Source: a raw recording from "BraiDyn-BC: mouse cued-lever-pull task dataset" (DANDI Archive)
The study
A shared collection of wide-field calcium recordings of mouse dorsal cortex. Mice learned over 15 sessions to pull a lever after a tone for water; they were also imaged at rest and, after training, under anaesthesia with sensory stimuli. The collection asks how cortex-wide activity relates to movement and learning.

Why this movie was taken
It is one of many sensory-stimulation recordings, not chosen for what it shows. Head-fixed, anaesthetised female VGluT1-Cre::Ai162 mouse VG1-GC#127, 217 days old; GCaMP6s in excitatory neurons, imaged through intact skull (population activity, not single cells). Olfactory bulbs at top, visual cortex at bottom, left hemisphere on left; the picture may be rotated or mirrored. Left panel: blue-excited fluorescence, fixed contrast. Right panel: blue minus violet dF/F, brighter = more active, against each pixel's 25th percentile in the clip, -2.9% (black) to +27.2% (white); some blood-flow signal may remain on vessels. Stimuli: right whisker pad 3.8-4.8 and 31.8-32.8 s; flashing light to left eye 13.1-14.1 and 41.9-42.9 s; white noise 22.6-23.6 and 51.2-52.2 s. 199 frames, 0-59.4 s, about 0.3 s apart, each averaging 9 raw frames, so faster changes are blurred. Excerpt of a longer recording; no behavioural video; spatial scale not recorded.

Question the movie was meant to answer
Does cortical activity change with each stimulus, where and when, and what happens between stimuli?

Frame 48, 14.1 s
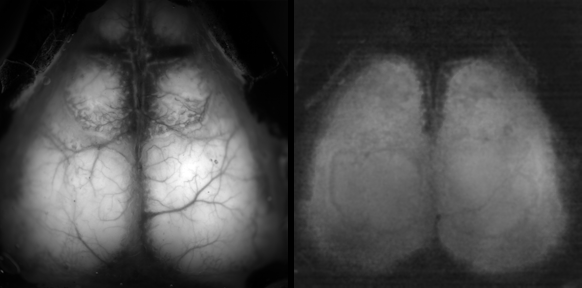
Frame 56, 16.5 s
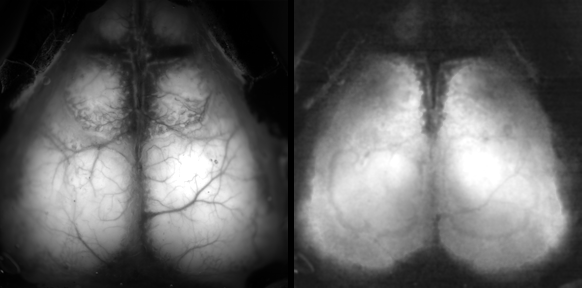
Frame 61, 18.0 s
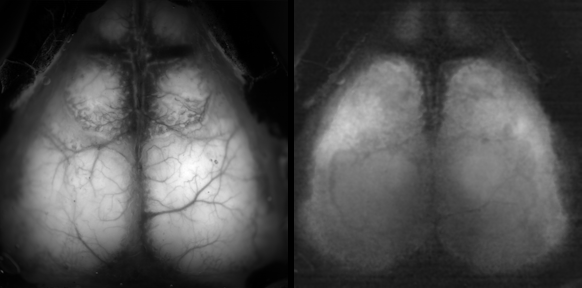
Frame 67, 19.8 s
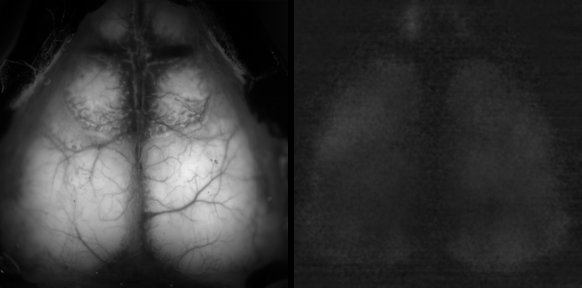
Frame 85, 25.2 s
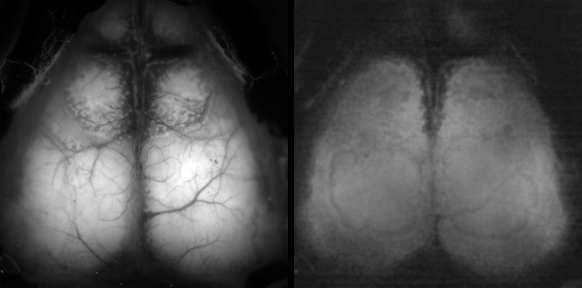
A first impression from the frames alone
A small posterior reactivation follows most large waves, as if visual cortex rebounds first. Frames: posterior cortex brightens alone or first at 7.2, 19.2, 26.4, 29.1-29.4, 35.1-35.4, 51.9 and 54.6-54.9 s, each roughly 0.5-2 s after a large wave has begun to fade. Most of these events stay local; the one at 26.4 s precedes a wave. The notes treat them as separate local events, but their repeated place after a wave suggests one rule. Inference: posterior cortex shuts down early, so it may recover excitability early, or thalamocortical rebound may drive it. Residual blood-volume change after each wave could also produce a delayed posterior signal.

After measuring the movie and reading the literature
Visual cortex pulses between cortex-wide waves under anaesthesia
In one minute from one anaesthetised mouse, the visual areas at the back of both hemispheres brightened on their own 13 times between larger cortex-wide waves, often about two seconds apart even with no recent wave, so the brightening after a wave need not be a rebound caused by it; two other anaesthetised mice did not show it.

Two limits come first. No electrophysiology or raw violet channel was available, so cause is untested. The test for a regular rhythm came out mixed.

Under anaesthesia this mouse's cortex alternates between cortex-wide waves and near silence. The first reader noticed that posterior cortex lights up again soon after most waves. That is real: 13 local posterior events occur while the rest is quiet, including all those listed. They are bilateral and mainly in the visual areas, sometimes with the midline. The same detector finds none in somatosensory or frontal cortex. Averaged over all 10 wave ends, visual activity dips slightly and rises at 1.2 s while the rest stays flat. Four events ride on a neighbouring wave and stand out only relative to the rest of the cortex.

Blood flow and motion are poor explanations. The events are in the uncorrected blue signal, are brief, and implied violet moves slightly the other way. Registration steps of about 0.115 pixel coincide with many events but predict only about 0.35%, downward. Frame averaging blurs timing to 0.3 s but cannot confine activity to visual cortex.

The 'rebound' rule is weaker. Six of 13 events are not the first after a wave; in the longest gap they come at 1.8, 3.9, 6.0 and 7.8 s with no new wave. First-event timing beats chance (7 of 10 gaps, p=0.013) only because no bilateral event falls within 1.1 s of a wave; allowing that dead time, p=0.18. A simpler reading is ongoing local active states that resume after a dead time. Five of six uninterrupted intervals are 1.8-2.1 s, but that window was chosen afterwards, and interval variability does not differ from chance (p=0.13). The events also lapse from about 20 to 24 s. A rhythm is suggested, not shown. Early recovery of visual cortex remains compatible; thalamic rebound is untested.

Two other anaesthetised mice (0 of 2) show no corrected local visual event, although injected 3% events were recovered 11 of 11 times. The awake movie of this mouse is not a comparable test. Depth of anaesthesia might explain the difference; it is not recorded.

In the passages read, the source paper uses these sessions only for trial-averaged sensory maps. Nearest is the report of local waves among global ones under isoflurane in rats; refractory periods of about 2 s and a local-global continuum are known in mice. Ten title-and-abstract searches found no visual-only train under this anaesthetic. It is a new case of a known kind, in one mouse for one minute. The next step is the full 15-minute recordings of all 25 mice.

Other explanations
1) Wave-triggered rebound, as the reader proposed. For: latency 1.2-1.8 s in 7 of 10 gaps, and a small early visual dip. Against: 6 of 13 events are not the first after a wave, and a dead time accounts for the timing. Early recovery of visual excitability overlaps with the best explanation; a thalamic origin cannot be tested here. About 25%. 2) Residual blood volume. Against: the event is in the blue channel; implied violet moves the other way, 0 to -1.0% (largest at 26.7 s); isolated events rise and fall within 0.6-0.9 s. Limit: violet was inferred from an 8-bit panel, not seen raw. About 3%. 3) Motion or registration. For: 0.115 px steps coincide with many events and correlate with visual activity in quiet frames (r=-0.58). Against: predicted effect about -0.35%, and several events have no step. The steps are probably caused by the brightness change and may explain part of the negative violet bump. About 3%. 4) Stimulus responses. 42.3 s probably is one; 51.6 s falls in white noise; the other 12 fall outside every stimulus. About 3% for the set. 5) Light leak on the posterior skull. Against: area-shaped maps with a changing left-right balance. About 1%.

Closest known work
Nearest: PMC7835516 (opened, passages), wide-field calcium imaging in rats under isoflurane burst suppression; after a first cortex-wide wave, later waves recur at delta frequency and some 'only propagated locally', with homotopic correlation. Same: bilateral local events mixed with global ones. Left as new: mouse, another anaesthetic, events confined mainly to visual cortex, occurring between waves in otherwise quiet cortex. PMC9722264 (opened, passages): V1 and S1 photometry plus wide-field imaging in mice; slow waves leave a refractory period of about 2 s, and slow waves are cited as sometimes local. Same: a post-wave dead time of similar scale. Differs: no visual-only train in the passages read. PMC5401891 (opened, passages): voltage imaging in mice; local and global waves described as a continuum; analysis limited to waves recruiting at least 50% of cortex. PMC10011502 (opened, passages): waves must involve at least 75% of pixels, so local events are discarded. PMC8790481 (abstract only): model in which local adaptation lets each area generate slow oscillations. Kuroki 2018, cited by the source: not opened.

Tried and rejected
Haemodynamic origin (violet reconstructed from the two panels). Motion origin (shift estimate and predicted size). Clipping of the corrected panel around 22-24 s (unclipped blue channel shows no bilateral event there; left ROI alone has 0.7 peaks at 21.0 and 22.8 s). Deconvolution constant. Wave-specific timing (shuffle with and without dead time). Rhythmicity (interval shuffles, a check: mixed). Selection of waves (average redone on all 10). Other areas as controls. Detector sensitivity in other mice (injection). Event maps were not all alike: 51.9 s correlates only 0.02-0.53 with the others, contaminated by neighbouring waves. Phase-correlation shifts were replaced by a least-squares estimate. Averaging 9 raw frames blurs timing to 0.3 s and could hide faster propagation or small lead-lag, but cannot create area-confined bilateral events; per-pixel 25th-percentile baseline changes level, not timing. The one-minute excerpt limits the count of intervals.

